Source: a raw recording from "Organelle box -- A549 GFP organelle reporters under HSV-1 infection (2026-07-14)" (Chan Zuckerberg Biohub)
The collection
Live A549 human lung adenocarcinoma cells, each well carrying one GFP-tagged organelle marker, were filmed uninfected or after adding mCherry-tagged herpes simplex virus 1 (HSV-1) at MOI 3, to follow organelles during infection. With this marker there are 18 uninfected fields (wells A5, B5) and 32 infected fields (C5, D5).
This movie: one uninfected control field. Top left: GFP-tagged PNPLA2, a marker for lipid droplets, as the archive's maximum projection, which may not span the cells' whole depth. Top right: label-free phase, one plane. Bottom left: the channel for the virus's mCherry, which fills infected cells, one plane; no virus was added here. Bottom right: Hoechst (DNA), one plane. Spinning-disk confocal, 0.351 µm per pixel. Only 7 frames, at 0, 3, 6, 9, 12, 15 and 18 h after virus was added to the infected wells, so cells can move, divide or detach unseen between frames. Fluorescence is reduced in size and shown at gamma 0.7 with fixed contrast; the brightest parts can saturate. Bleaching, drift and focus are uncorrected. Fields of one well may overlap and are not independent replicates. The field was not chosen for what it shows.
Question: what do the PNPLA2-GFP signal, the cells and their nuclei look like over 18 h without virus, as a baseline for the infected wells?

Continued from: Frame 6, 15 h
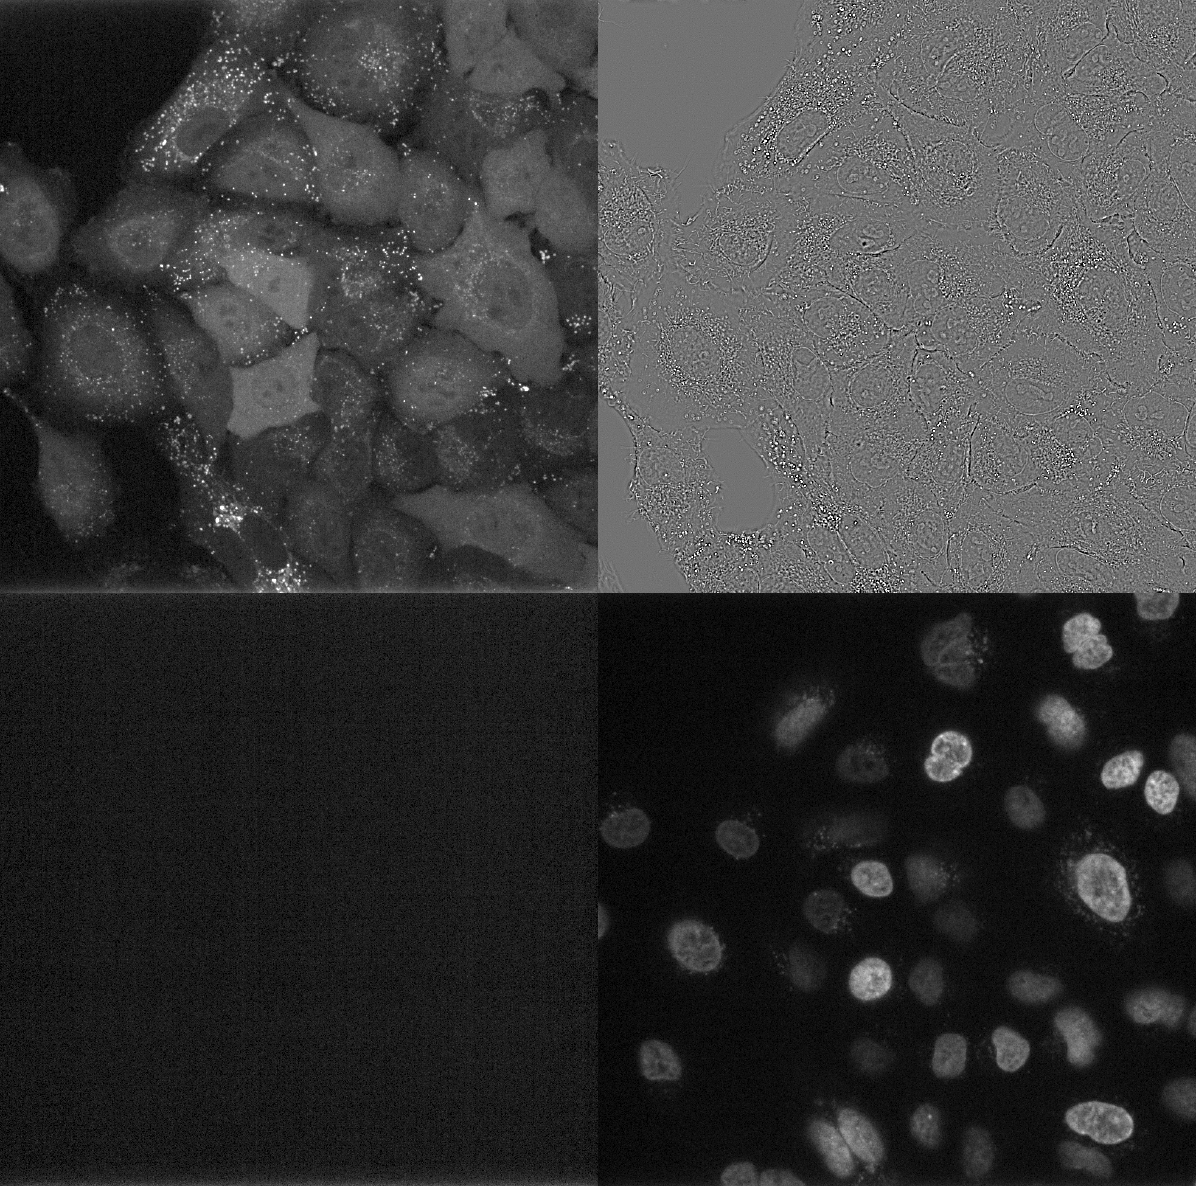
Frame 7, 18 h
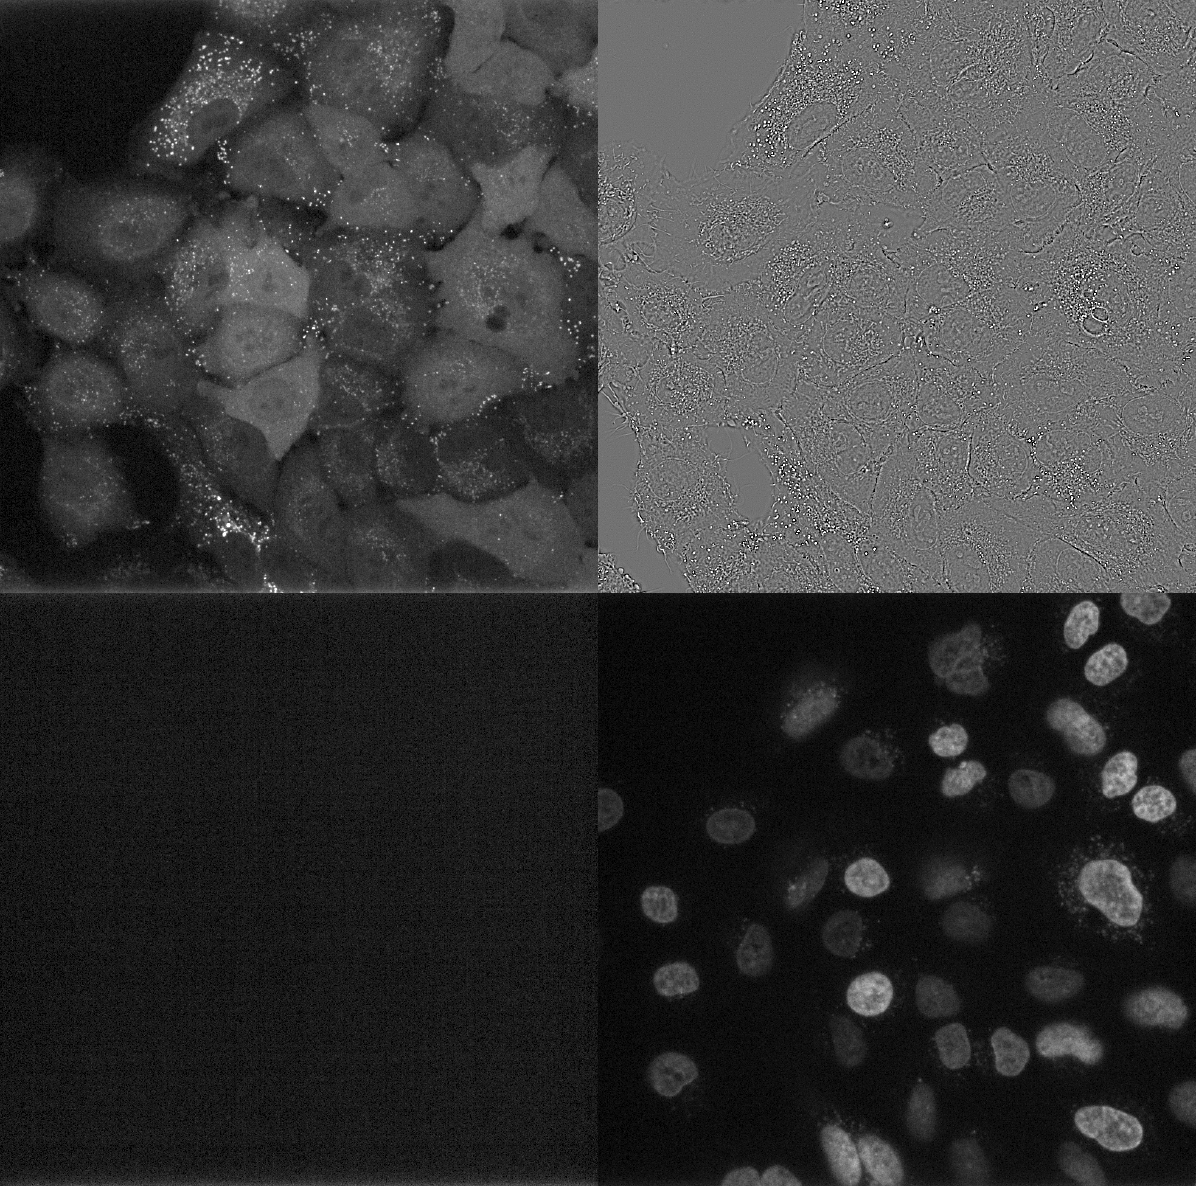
Cells keep dividing to the end. In the large left-edge cell, one nucleus has been replaced by two smaller ones in separate spread cells. Both carry scattered PNPLA2 puncta, so droplets were probably partitioned between daughters, though the mitosis went unseen. The two-lobed, clumped nucleus noted at 15 h has also become two compact nuclei in apparently adjacent cells, consistent with early condensation then; one is irregular with a small bright bud, perhaps a minor segregation error. The abutting nuclei first seen at 12 h now sit apart across a clear cell border. The failed-mitosis cell survives with its creased, multilobed nucleus.

In the large cell on the right, two round PNPLA2-free voids, about 7 and 5 µm wide, press beside the nucleus, which is now indented there; phase shows a ring at each. A smaller ringed void, about 4 µm, already lay at this nucleus at 12 h but was not clear at 15 h. These are probably fluid vacuoles, since a droplet might be expected to carry a PNPLA2 rim.

The punctate upper-edge cell stays densely dotted, yet across the field bright puncta are now about a fifth as dense per cell area as at 0 h. Over 18 h without mCherry, this thinning, cell-to-cell variation, division, migration, abnormal nuclei and vacuoles all belong to the baseline.

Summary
PNPLA2 starts triglyceride breakdown on lipid droplets. Here its signal was punctate, probably on droplets, over a diffuse pool that was probably unbound or membrane-associated. At 0 h many cells held dense puncta in a gapped sheet. Bright puncta per cell area fell by almost half by 3 h and by about four-fifths by 18 h; counting fainter puncta too, the fall was about two-fifths. Puncta also regrouped toward cell edges, around nuclei or through the cytoplasm, while the upper-edge cell stayed dense. Dimming of the diffuse signal is too small to explain the whole fall. Droplet consumption, PNPLA2 release, dilution by division, cell spreading or focus could contribute.

The cells migrated, spread from about two-thirds to nearly nine-tenths of the field, and kept dividing. Anaphases were caught at 9 and 12 h, and other divisions were inferred from paired nuclei in every interval. One probably binucleate cell entered multipolar anaphase at 9 h and was a single cell with a multilobed nucleus from 12 h. One large cell showed a small vacuole-like void at 12 h and two larger ones at 18 h. I identified no clear death, though cells could have been lost unseen.

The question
The movie answers this partly. Without virus, PNPLA2 is punctate and diffuse in proportions that differ between cells (all frames), and bright puncta thin out between 0 and 18 h. Three other uninfected fields, one from this well and two from A5, also lose about two-thirds to four-fifths of their bright puncta per cell area, so fewer puncta in infected wells would need time-matched controls. Cells remain mostly spread, with rounding or contraction around division (9 and 12 h), and fill much of the open space. Most nuclei stay oval and intact, but clumped (6 and 15 h), multilobed (12–18 h) and indented (18 h) nuclei also occur. The mCherry channel stays empty. Four fields from two wells cannot give the full well-to-well range, and three-hour gaps prevent secure lineages or rates.

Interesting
1. A cell with two nuclei at 0, 3 and 6 h showed three chromatin groups at 9 h, then one lobed nucleus. Binucleation, with its extra centrosomes, may have led to failed cytokinesis and polyploidy. In heat-stressed cancer lines, polyploid cells made by cytokinesis failure divide multipolarly more often than bipolarly (PMC6721694). I am fairly confident of the multipolar anaphase, less so of the lineage. Minute-scale imaging with centrosome and histone markers would test it.

2. The central pair with bright diffuse PNPLA2 stayed sparsely punctate from 6 to 18 h, while the upper-edge cell stayed dense. High PNPLA2 may deplete droplets, or overexpression may mask puncta. My confidence is very low, because across small patches of the field diffuse brightness did not predict how many puncta were present at any time. Neutral-lipid staining against GFP level, with and without the human ATGL inhibitor NG-497 (PMC9011347), would separate these.

3. Hoechst specks surround many nuclei, including dim ones, and nuclear brightness varies severalfold. Dye trapping in lysosomes could contribute, as could variable Hoechst efflux: A549 contains a dye-effluxing side population rich in ABCG2 (PMC3497614). Focus and DNA content may also matter. I am moderately sure of the pattern, not its cause. LysoTracker, an ABCG2 inhibitor and z-stacks would test it.

